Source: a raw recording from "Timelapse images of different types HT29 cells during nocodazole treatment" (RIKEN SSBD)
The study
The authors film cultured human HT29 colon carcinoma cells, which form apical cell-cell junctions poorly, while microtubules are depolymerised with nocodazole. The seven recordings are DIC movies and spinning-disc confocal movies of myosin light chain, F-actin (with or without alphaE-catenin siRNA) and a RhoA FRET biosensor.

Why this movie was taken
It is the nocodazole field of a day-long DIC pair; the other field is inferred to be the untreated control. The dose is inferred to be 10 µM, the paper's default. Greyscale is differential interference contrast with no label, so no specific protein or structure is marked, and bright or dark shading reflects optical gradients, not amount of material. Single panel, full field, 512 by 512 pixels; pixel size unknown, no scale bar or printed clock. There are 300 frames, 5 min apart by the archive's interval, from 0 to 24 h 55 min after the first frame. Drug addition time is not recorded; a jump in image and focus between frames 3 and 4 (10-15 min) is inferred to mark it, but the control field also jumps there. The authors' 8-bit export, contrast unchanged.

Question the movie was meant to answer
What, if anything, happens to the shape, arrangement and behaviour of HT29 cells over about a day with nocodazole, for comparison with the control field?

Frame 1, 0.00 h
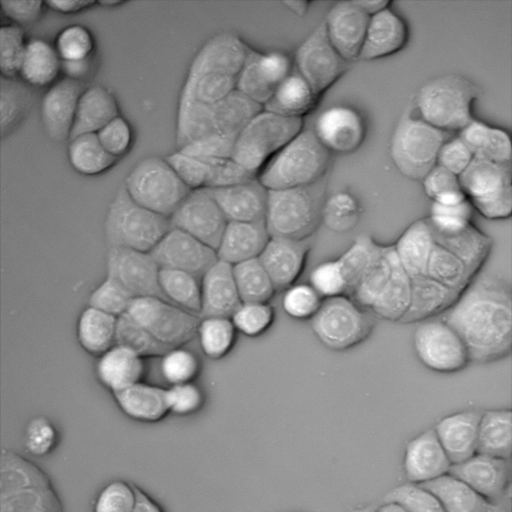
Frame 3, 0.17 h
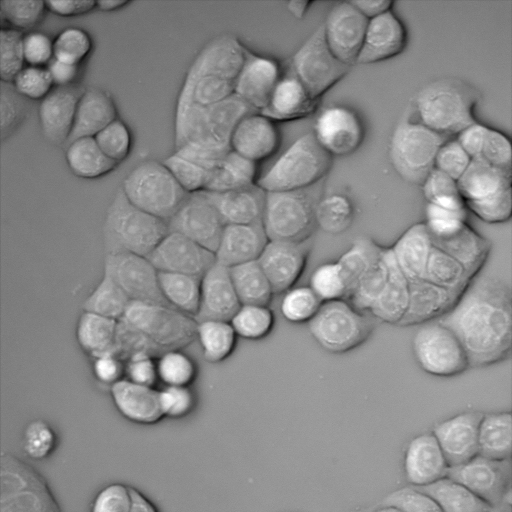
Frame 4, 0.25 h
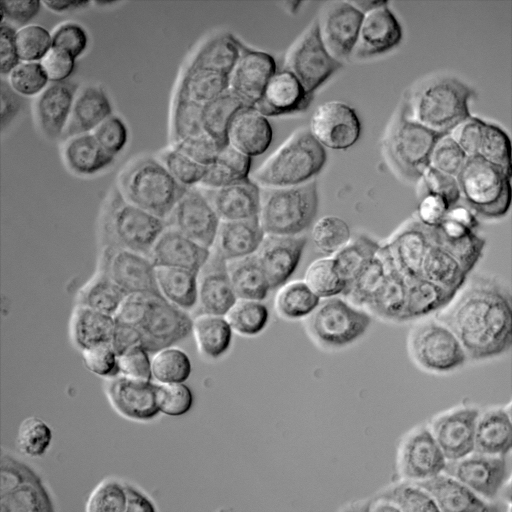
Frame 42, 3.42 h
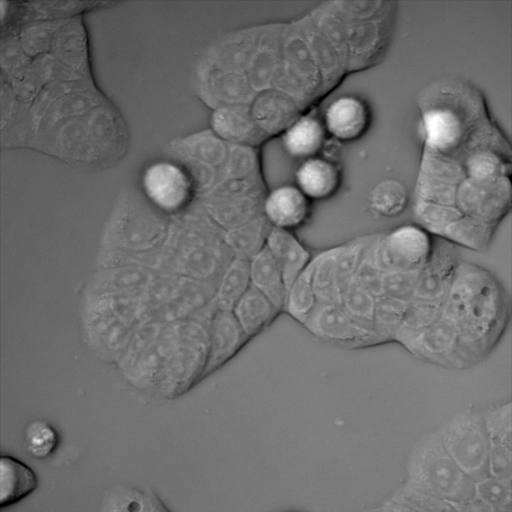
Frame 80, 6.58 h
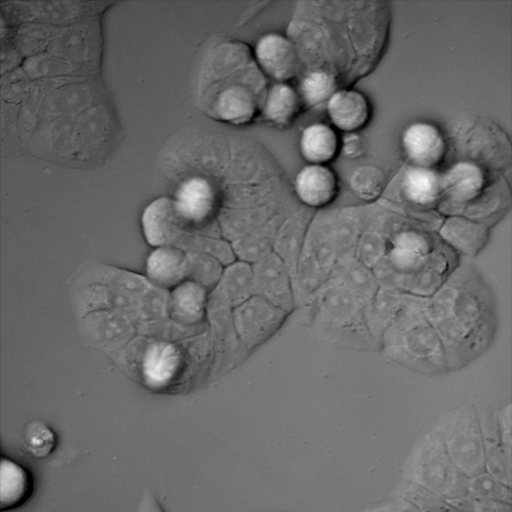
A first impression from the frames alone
Sheet smoothing has two phases: borders vanish within about 25 min, then return as fine sharp lines over hours. Seen: at 0.25 h the cells are separate raised units with clefts. By 0.67 h the islands are smooth sheets with almost no visible borders, and most rounded marginal cells have been absorbed. From about 2 to 5 h thin sharp borders return, without the old clefts. Known: HT29 cells form apical junctions poorly, and microtubule loss can activate RhoA through GEF-H1 in other cells. Inference: fast contraction and height equalisation may be followed by slower junction building, rather than one contractile step. A focus change at the start could add to the fading, but it does not explain the absorbed round cells or the later return of borders.

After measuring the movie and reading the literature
Drug smooths cancer-cell islands; fine borders return patchily
When the drug nocodazole is given to HT29 colon cancer cells, the deep grooves between them flatten within about half an hour, as the authors already reported, and over the next hours faint thin border lines reappear in some parts of the islands but not in others.

Two needed tests cannot be run here: a second nocodazole field was not available, and one unlabelled DIC plane cannot separate junction state, cell height and focus. What follows concerns one treated and one control field.

HT29 cells start as raised separate units with grooves between them. Within 15-25 min of the image jump that probably marks drug addition, 3 of 3 measured islands become low-relief sheets: relief falls by half or more and long dark borders by about 80-90%. Blebby surfaces appear in passing. The control has a similar handling and focus jump and loses some fine contrast, but 3 of 3 zones keep their relief, so focus alone cannot explain the smoothing. Not every marginal cell is absorbed: two spread ones round up and stay outside.

This phase is known. The likely source paper, PMC5705652, reports gaps starting to disappear around 20 min, temporary blebbing, RhoA activation within 10 min and a need for GEF-H1. Those mechanisms are theirs; I saw only shape.

The second phase is weaker than proposed. Borders do not vanish fully: thin arcs remain at frames 8-14. With brightness normalised and outer edges and rounded cells masked, long lines rise between 0.7-1.6 h and 3.7-5 h in 3 of 5 zones, and not in the left half of the main island or the lower-right island. By tiles, 18 of 40 rise and 6 fall; in the control 11 of 42 rise and 10 fall, and no control zone rises. Mean ridge strength does not rise. A return in all islands is not confirmed.

The cause is open. Density 30-50 px from rounded cells more than doubles, which fits local pulling, but there is no rise right beside them, and most gain is in the interior, not at free edges. Focus remains a real rival: sharpness rose with lines in two zones and fell where lines stayed away, though the lower-right and upper-left islands go the other way. Slow junction building is less likely, because the paper finds ZO-1 and E-cadherin gathered at apical edges by 1 h, but nothing here measures junctions.

In sum, the fast smoothing is solid and published. What may be left as new is a patchy return of thin lines, for which I found no account in the passages read or by search. The 8-bit single-plane export could not create the smoothing, but the choice of plane could have produced part of the return. A z-stack with a junction marker over 0-5 h would decide.

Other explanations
1) Focus or height relative to the focal plane as main cause of the return, about 30%. For: the plane is not controlled; sharpness (fine/coarse) rose with the lines in the right half (0.725 to 0.815) and right island (0.799 to 0.831), and fell in the left half, where lines did not return (0.915 to 0.840). Against: lower-right sharpened (0.820 to 0.879) and lost lines; upper-left did not (0.823 to 0.804) and gained them. More lines also raise this index, so it is not an independent focus measure. Fixed debris got no sharper. A z-stack is needed.
2) Slow junction building after fast contraction (first reader), about 20%. For: the gain is largest in the island interior. Against: the source paper finds ZO-1 and E-cadherin already at apical edges at 1 h; 2 of 5 zones show no return by 5 h. No junction label, so untestable here.
3) Focus as the whole cause of the smoothing, below 3%. The control has a like jump and loses fine contrast, but keeps relief and long borders.
4) Exposure or export contrast, below 5%: normalised; noise steady.

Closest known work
PMC5705652 (opened, likely source; nearest): same cells, drug and smoothing time, with mechanism. Left as new at most: a weak, patchy return of thin lines over 1-5 h, not described in the passages read. PMC1444913 (opened only at a short Methods passage; abstract seen): microtubules and apical junction disassembly in intestinal cells after calcium removal; different assay. PMC9520027 (abstract only): LPA promotes apical junction organisation in EpH4 cells; different cells and trigger. PMC7399486 (abstract only): GEF-H1/RhoA after microtubule loss in MDA-MB cells; same pathway, not a sheet.

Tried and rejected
My earlier idea that returning lines lie along free concave edges: by measurement the 10-20 px edge band barely gains, the interior does; dropped. Nearness to rounded cells: mixed, as reported. My earlier statement that sharpness does not improve held for one box covering much of the main island, not for each zone; corrected. Mean ridge strength did not show the return; it also picks up nuclear rims, so long connected lines were used; these detect the plain borders of frames 1-3 and of the control. First zones included outer edges; repeated with edges eroded. The quiet islands were inspected by eye: fine lines visible at times in both, faint in the lower right. Further searches gave no report of fade and return.

